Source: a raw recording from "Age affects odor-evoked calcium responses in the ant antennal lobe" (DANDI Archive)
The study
The authors image odour-evoked calcium signals in the antennal lobe of living clonal raider ants (Ooceraea biroi), about two weeks or two months old, to ask whether odour coding differs with age. Ants receive one of five general odorants or two alarm pheromones, at 3% or 48% in paraffin oil, or the solvent alone.

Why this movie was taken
It is one of many recordings, not chosen for what it shows. A 20-day-old worker (young group) is given 48% ethanol, a general odorant, triggered from 2.4 to 7.4 s. GCaMP6s in Orco-positive olfactory sensory axons reports calcium in glomeruli of the right antennal lobe (up lateral, right anterior). Two-photon, 40 volumes 1.21 s apart, 0 to 47.18 s; pixels 0.385 µm. Top row: mean of 4 planes 25-70 µm deep; bottom: 4 planes 85-130 µm deep; other depths are missed. Left: fluorescence. Right: change from the first 3 volumes (dark grey none, brighter a rise, black a fall). Aligned in x and y only; depth shifts can cause flicker or mottling, and bleaching slow dimming; neither is corrected.

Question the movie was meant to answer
Does calcium in the antennal lobe glomeruli change when this young ant is given ethanol, and if so where, when and for how long?

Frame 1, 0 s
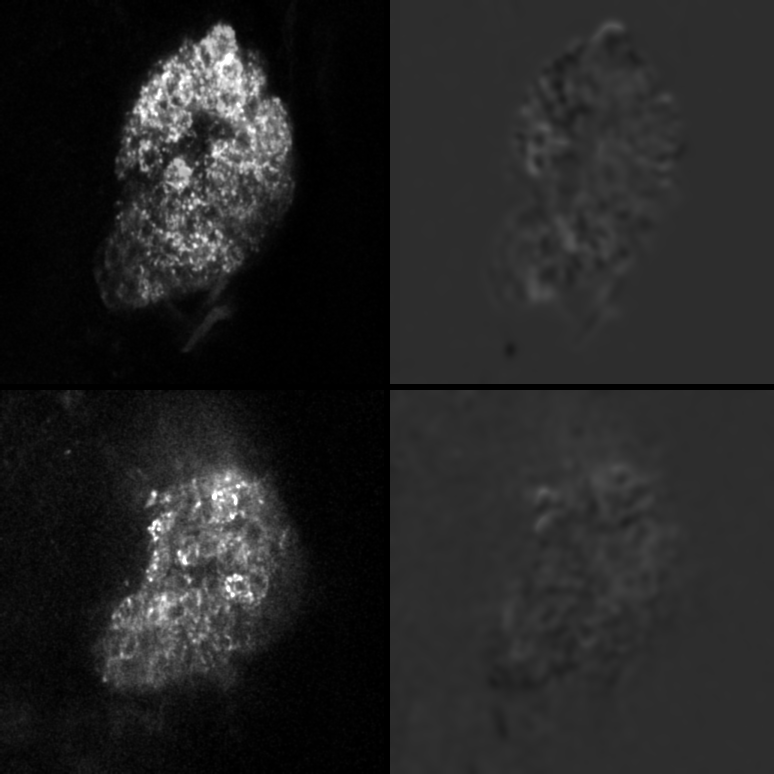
The right antennal lobe of this worker is at rest: its sensory axon terminals hold baseline calcium, and ethanol will not be triggered until 2.4 s. Odorant receptors work with the co-receptor Orco in antennal neurons, whose axons carry spikes into the lobe and end in glomeruli. In insects generally, neurons sharing a receptor tend to converge on the same glomerulus, so an odour becomes a spatial pattern, and clonal raider ants have roughly 500 glomeruli to build it with. Spikes open calcium channels in the terminals, driving transmitter release onto projection and local neurons. GCaMP6s follows that presynaptic calcium, but only in Orco-positive axons, and its slow decay will outlast brief firing.

Resting GCaMP6s already outlines packed glomeruli, several as granular rings around dimmer cores, probably because the terminals concentrate near the rims. The dark area within the lateral half of the shallower lobe probably holds tracts or neuropil without labelled axons. A thin labelled process lies just outside the medial end, perhaps a small axon bundle.

The change maps show only faint, fine mottling, with no whole glomerulus standing out. This volume belongs to the baseline, so that is expected and says nothing yet about ethanol. The test is whether particular glomeruli rise, and for how long.

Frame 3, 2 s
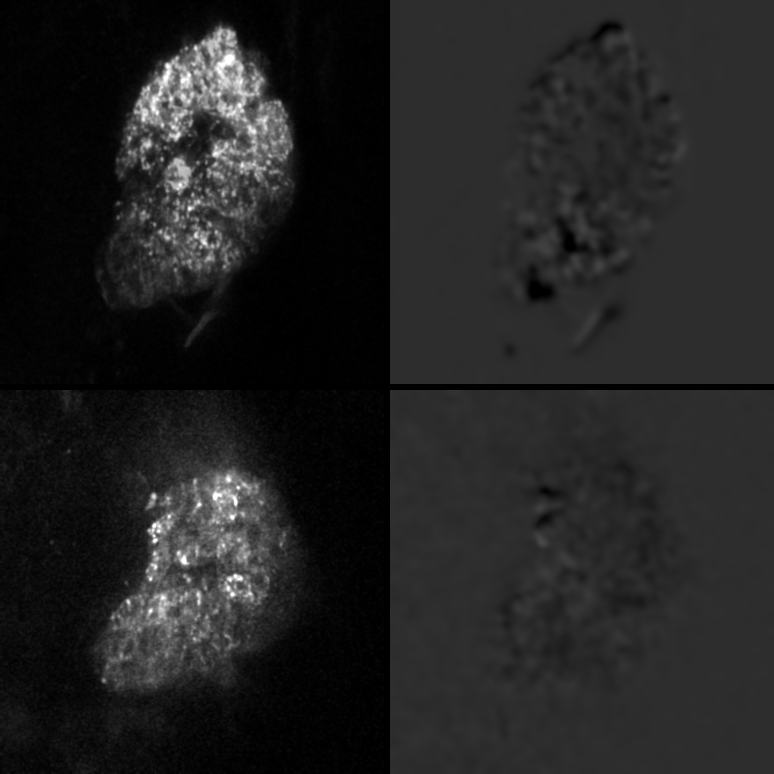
The sensory axons show no ethanol-evoked calcium rise yet, as expected: the trigger opens only around this volume, and vapour must still reach the antenna, bind receptors and make the axons fire. No whole glomerulus brightens at either depth.

The new feature is a loss of GCaMP6s signal in two compact patches in the medial part of the shallower lobe, which were slightly brighter than the baseline average at the start. Quieter firing there is possible, but the tissue probably moved. The thin process beyond the medial end changes position and shows paired rise and fall, the lateral tip has a dark rim, and a few bright deep terminals along the posterior edge show similar displaced pairs. A small shift in depth could carry bright terminals out of the sampled planes.

Because this volume is itself part of the baseline, these patches are poor evidence for odour inhibition, and later changes there need caution.

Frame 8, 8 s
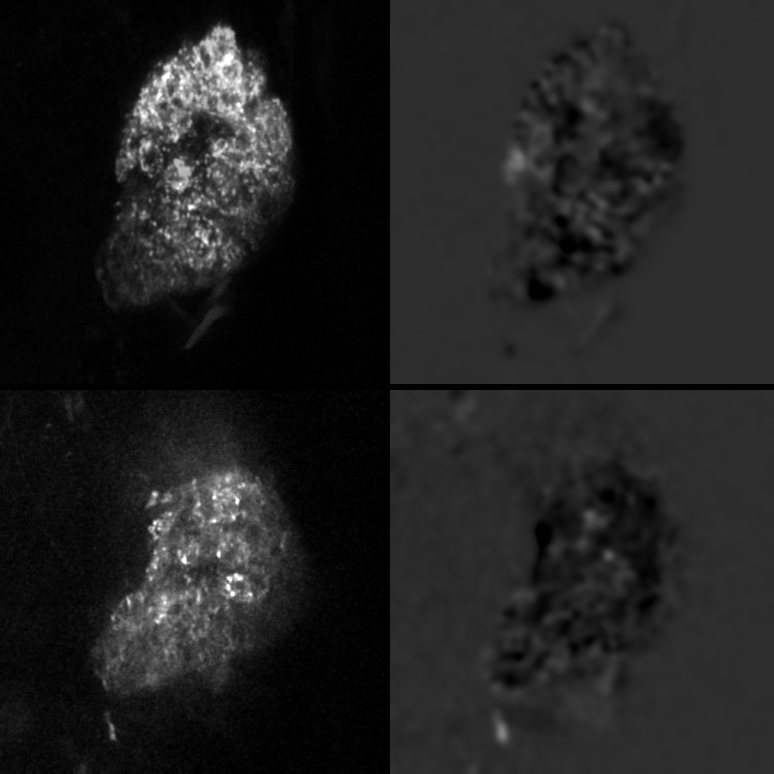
A small group of sensory axon terminals on the posterior edge of the shallower lobe, about midway between its lateral and medial ends, has probably begun to respond to ethanol. Their GCaMP6s signal first clearly rises at about 6 s, 3.6 s after the trigger, by about 15%, and reaches about 33% now, about 1 s after the trigger closed. Odour delivery, receptor activation and the indicator's slow kinetics could all contribute to that lag. The rise is compact, about 8 µm across, no more than one glomerulus, so ethanol probably recruits few of the receptor types sampled here.

In the lateral half of the deeper lobe, two smaller spots start to brighten over the same volumes and reach about 13-18% by 7-8 s. Their timing fits ethanol too, but they are too small and weak to call yet. A spot in the deep medial lobe brightens earlier, at 5 s, and is gone by 8 s; so brief a rise is more likely shifting terminals.

In this last volume the deeper lobe dims overall, while the shallower lobe's mottling strengthens both ways with its mean unchanged, just as a thin process appears beyond the deep medial end. A depth shift probably explains much of this. The medial dark patches had faded by 4 s and returned, which supports movement over odour inhibition. Movement could also contribute to the posterior rise, but its persistence over three volumes favours activity.

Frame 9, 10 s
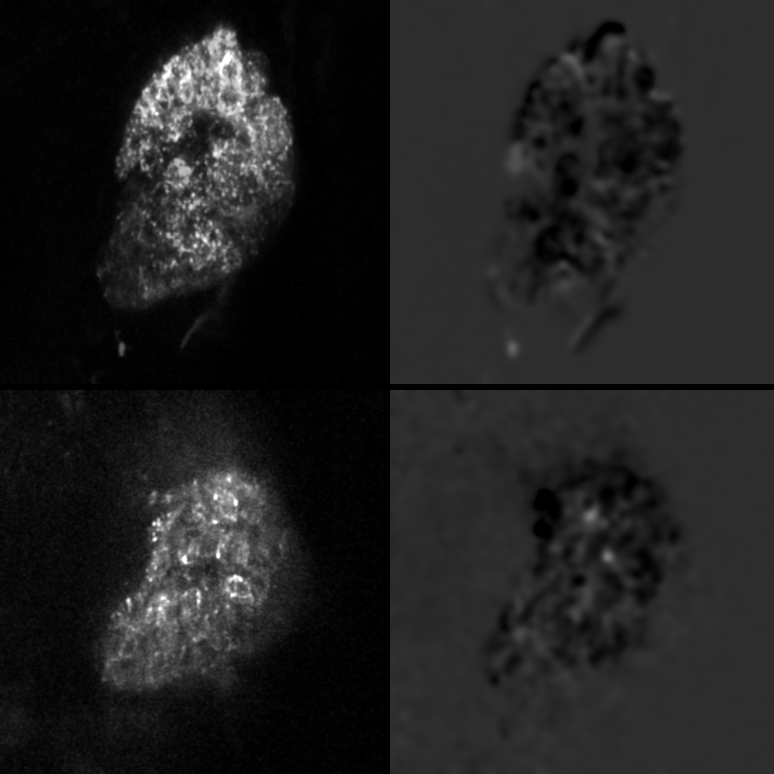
The sensory terminals in the posterior-edge glomerulus are probably past their peak. Their GCaMP6s signal is still about 16% above baseline but half that of one volume earlier, about 2 s after the trigger closed. Falling spike rates as ethanol clears, with pumps and exchangers removing presynaptic calcium, would produce such a decline, and GCaMP6s would blur its timing. Meanwhile the two small spots in the lateral half of the deeper lobe, which had been building since 6-7 s, reach about 27-30%. They are only 4-5 µm across, smaller than the posterior patch and set among mottling, but their gradual growth after odour onset makes a response possible there too.

The lobe also moved in depth, so neither the dimming nor the deep jump is purely a measure of calcium. The thin process beyond the medial end has left the deeper planes, and a compact profile now appears at nearly the same place in the shallower ones, so the two may be parts of one fibre. The lateral tip regains a dark rim and the medial dark patches change shape, again fitting displaced terminals better than odour inhibition.

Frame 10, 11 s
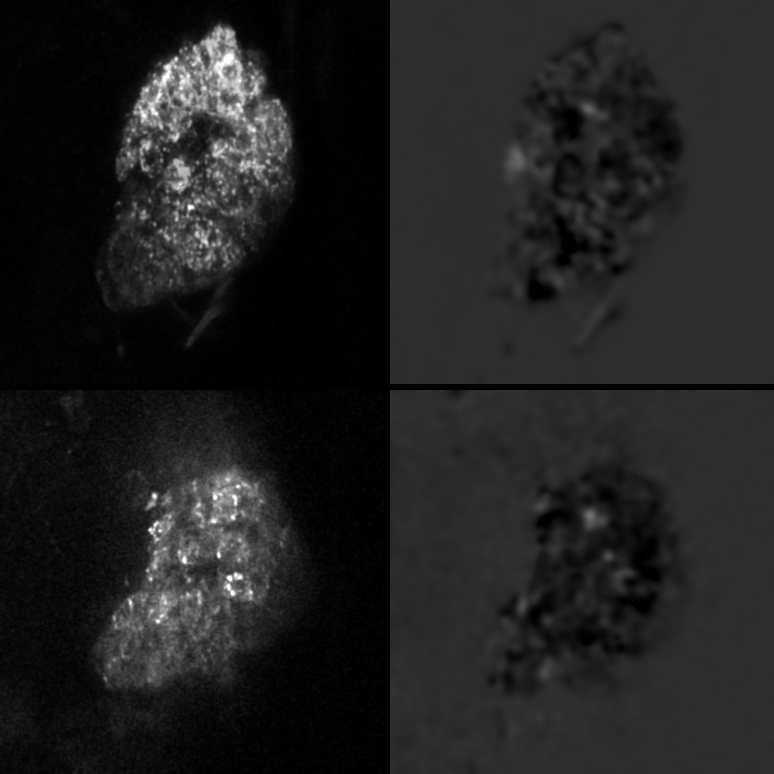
The terminals in the posterior-edge glomerulus still hold raised calcium about 3.5 s after the trigger closed. Their GCaMP6s signal recovers from about 16% to 26% above baseline, so much of the dip at 10 s was probably movement. Measured against the terminals around it, the site has changed little since 8 s. Lingering ethanol, continued firing and slow indicator decay could all sustain the rise.

The tissue seems to have moved partly back: the compact profile beyond the medial end is gone, the thin process there is clearer, and the lateral tip's dark rim eases. Two dark patches on the deeper lobe's posterior edge have largely refilled as bright terminals reappear. That the posterior rise survives this shift favours a real response.

In the deeper lobe, the larger lateral spot persists at about 23% while its smaller neighbour drops from about 30% to 9%. It lies beside bright terminals, so a weak response and displacement both remain possible. Losses along the anterior edge and in the medial shallower lobe change shape again, which is poor evidence for inhibition.

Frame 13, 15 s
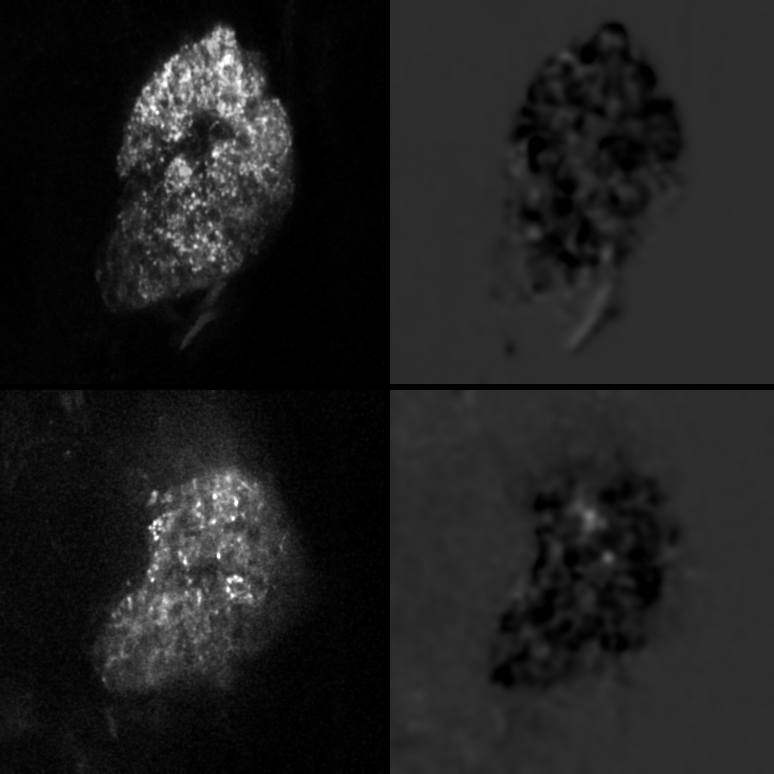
The posterior-edge terminals hold raised calcium until about 13 s, roughly 6 s after the trigger closed, then their GCaMP6s signal falls almost to background within one volume. So sharp a drop is suspect for a slow indicator. In the same volume the ringed glomerulus beside them loses its outline, losses spread through the shallower lobe and the lateral tip darkens, all signs of a depth shift; the tip also darkened when the signal dipped at 10 s. Measured against the terminals around it, the site is still about 30% above its starting level, down from about 40%. Most of the sudden fall is therefore probably movement, laid over a slower decline as ethanol clears and calcium is removed.

In the deeper lobe, the larger lateral spot has stayed about 23-27% above baseline since 10 s. Its smaller neighbour, which had dimmed at 11 s, is raised by about 16-19% in all three new volumes. A slower, weaker ethanol response is possible at both, but the bright terminals there also rearrange, so displacement remains a rival. The widespread losses still look like movement, perhaps with bleaching, rather than inhibition.

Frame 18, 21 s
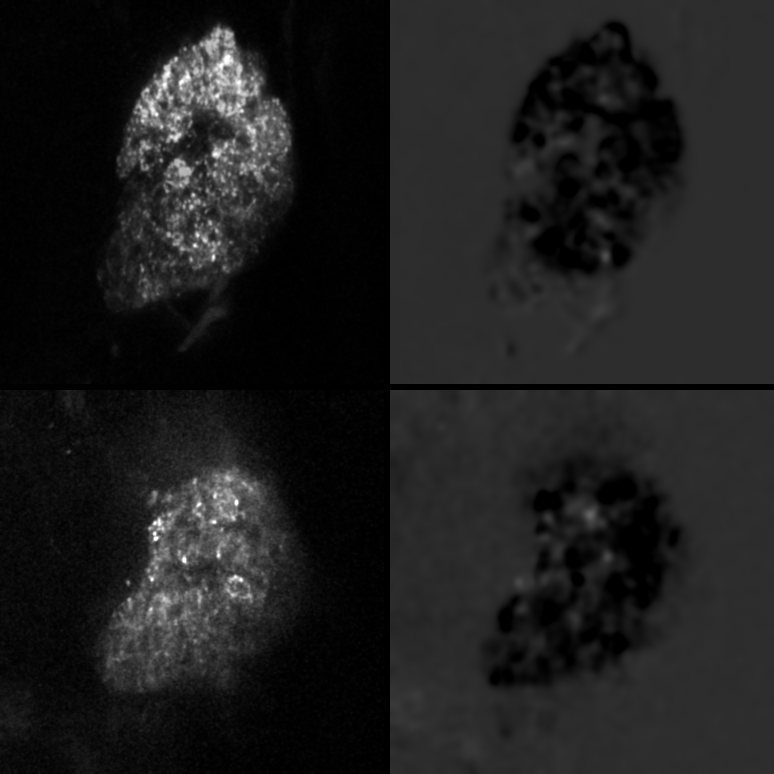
The posterior-edge terminals still hold some raised calcium at about 16 s, more than 8 s after the trigger closed: their GCaMP6s signal returns to about 18% for one volume, then falls to a faint trace. Because the lobe around them has dimmed too, the site stays some 25% above its starting level relative to its neighbours until 19 s. A response fading through movement is most likely; in another ant species too, many antennal-lobe responses return to baseline over several seconds after the odour stops [PMC2841603]. The thin process beyond the deep medial end reappears at 16 s, as it did when the rise peaked at 8 s, but the terminals were also bright at 7, 11, 12 and 13 s without it.

The larger deep lateral spot peaks at about 32% in the 16 s volume and then fades to about 18% by 21 s, while its smaller neighbour falls to a few per cent. A slow rise and fall like this suits lingering ethanol or sustained firing, though shifting bright terminals could contribute.

The broad losses ease at 16 and 19 s and deepen at 17 and 21 s. Swings that reverse within seconds are movement rather than bleaching or inhibition. Beneath them both depths have dimmed by about 15-20% since the start, which bleaching or a slow depth drift could explain.

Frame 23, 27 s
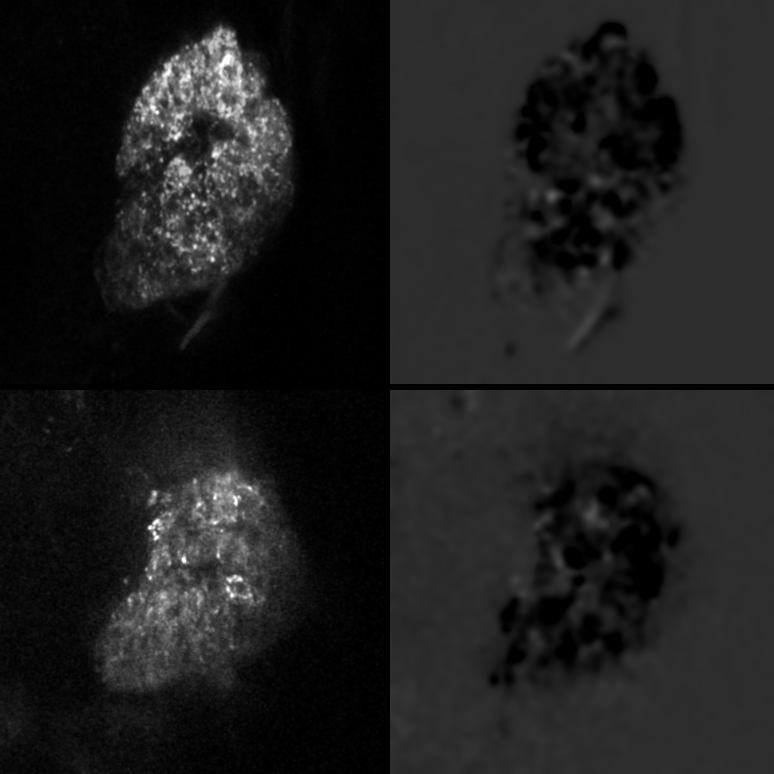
The posterior-edge terminals are close to resting calcium. Their GCaMP6s signal is only a faint trace at 22 and 23 s and no longer stands out at 27 s, nearly 20 s after the trigger closed. They have dimmed less than the terminals around them, so a small remnant of the response is possible. Ethanol clearance and calcium removal would explain the decline, although tissue depth still affects the measurement.

A different small group of terminals, medial to that glomerulus and beside the ringed one, brightens from 23 s, reaches about 26-29% at 24 and 25 s, and weakens a little by 27 s. It is smaller than a whole glomerulus and starts about 16 s after the trigger closed, so displaced bright terminals or spontaneous firing are likelier than an ethanol response. Movement is evident: a compact profile beyond the medial end is clear at 25 s but absent at 24 and 27 s, and the ringed glomerulus loses its outline at 27 s as broad losses deepen again.

The deep lateral spot has fallen from about 32% at 16 s to about 11% now. So gradual a decline over some 10 s looks more like calcium returning to rest after a slow response than a fixed displacement, but it runs alongside dimming of the whole lobe and does not settle the matter.

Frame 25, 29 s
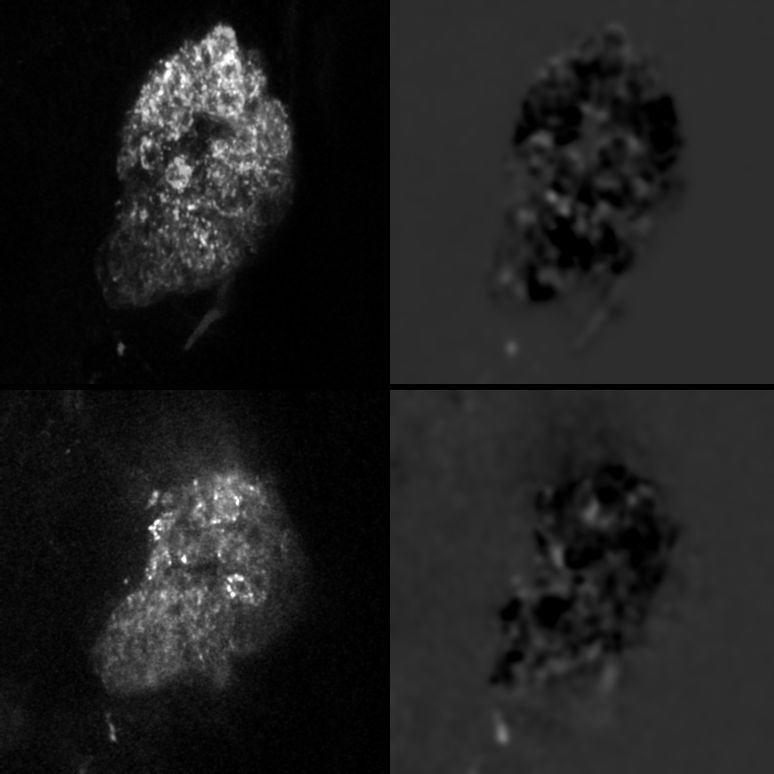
The sensory terminals show no new response that can be attributed to ethanol, more than 21 s after the trigger closed. The lobe mainly moves in depth: the lateral tip loses its dark rim and broad losses ease at 28 s, then at 29 s a thin process beyond the deep medial end and a compact profile beyond the shallower one reappear together. Their joint appearance suggests a fibre spanning both depth ranges, or two neighbouring fibres.

The deep process is now as bright as it was at 8 s, when the posterior-edge rise peaked, yet those terminals sit near baseline. Returning tissue depth alone therefore does not recreate the early rise, which strengthens the case that it was calcium.

The same shift brings the ringed glomerulus's outline back and exposes a small ring of terminals on the posterior edge, near the earlier response, with at most a slight rise. Depth can still reveal or hide such structures here.

The small terminal group medial to the ringed glomerulus stays about 26% above baseline but changes shape, which fits displaced bright terminals. The deep lateral spot, far below its peak at 16 s, dips at 28 s and partly recovers at 29 s, a movement swing on a slower decline.

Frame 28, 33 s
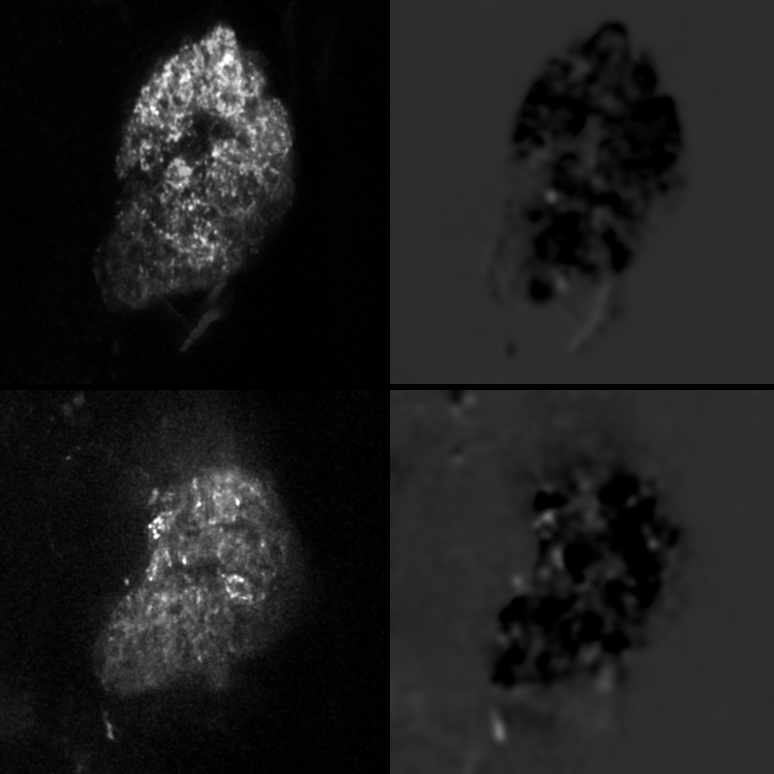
The sensory terminals show no new ethanol-evoked calcium rise up to 33 s, about 25 s after the trigger closed. The posterior-edge glomerulus stays slightly below baseline in every volume, consistent with its terminals having returned to resting calcium, even though the deep medial process remains visible throughout.

The deep lateral spot weakens from 30 s and is hardly raised at 33 s, completing a decline that has run since 16 s. A slow calcium decay could end this way, but neighbouring terminals dim in the same volume, so its final fading does not separate activity from displacement. A new rise on the deep posterior edge at 33 s sits against an equally new loss, as expected if bright terminals shifted. The small terminal group medial to the ringed glomerulus holds about 26-29% at 30 and 31 s, then shrinks to a spot.

The shallower lobe dims a little further from 30 s, and at 33 s losses deepen at both depths as the lateral tip's dark rim returns, again favouring movement over inhibition.

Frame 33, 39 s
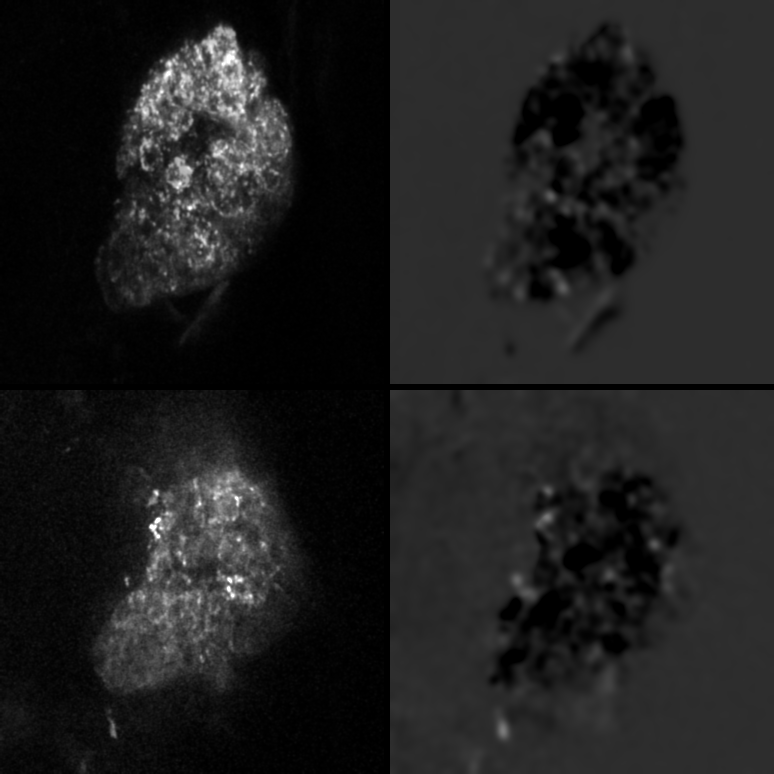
The sensory terminals show no new ethanol-evoked calcium rise up to 39 s, almost 32 s after the trigger closed, and the earlier posterior-edge response does not return convincingly. A small ring of terminals near it becomes clear again, with a slight rise along its rim at 35, 38 and 39 s. That rise borders a marked loss, so bright terminals shifting in depth explain it better than renewed firing.

The strongest rise now is among bright terminals on the deep posterior edge, about 38% at 34 s and still about 30% at 38-39 s, but it halves at 35 s and recovers. Its late start, these swings and the losses beside it point to displaced terminals. The small group medial to the shallower ringed glomerulus also stays about 20-27% above baseline, with the same likely cause.

The lobe is still moving: the deep medial process fades by 35-36 s and returns at 38 s, while the shallower one brightens at 38 s and shifts sideways at 39 s. A bright ring of deep terminals also breaks into separate spots.

Two glomerulus-sized losses in the lateral half of the shallower lobe, one posterior and one anterior, are now fully dark throughout. They had been building since about 20-25 s. Such steadiness suggests a lasting shift in depth, perhaps with bleaching. Lower resting activity is not excluded, but a slow build-up after the odour makes direct odour inhibition unlikely.

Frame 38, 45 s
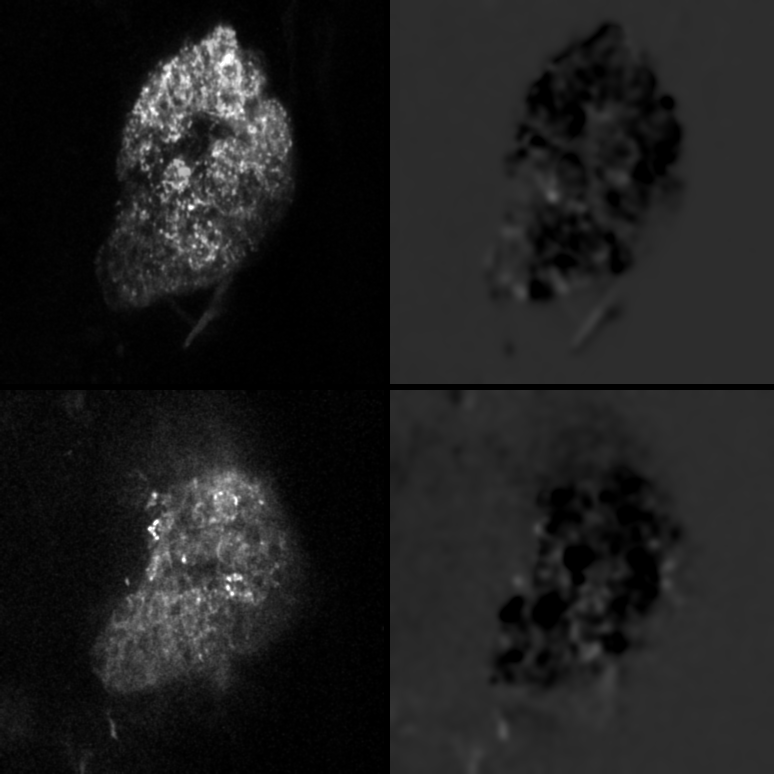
The sensory terminals still show no convincing ethanol-evoked calcium rise, now almost 38 s after the trigger closed. At 44-45 s a faint rise appears in the shallower lobe, about 13 µm medial and anterior to the early response site. Its brightest part is the small terminal group that has come and gone since 23 s, which dips to about 9% at 42 s and returns to about 22%. It is weak and accompanied by easing losses around it, so a return of depth explains it better than renewed firing.

In the deeper lobe, the main posterior-edge rise present at 39 and 40 s falls away at 41-42 s and is gone by 45 s, probably because displaced terminals moved again; a smaller spot farther medially on that edge stays slightly raised. The deep medial process vanishes from 40 to 44 s and returns faintly at 45 s, so the tissue is still moving.

The lateral posterior loss partly breaks up by 45 s, which weakens the case for a lasting shift or bleaching there. Several compact deep losses do persist throughout; displacement with some bleaching is likely, and lower resting activity cannot be excluded.

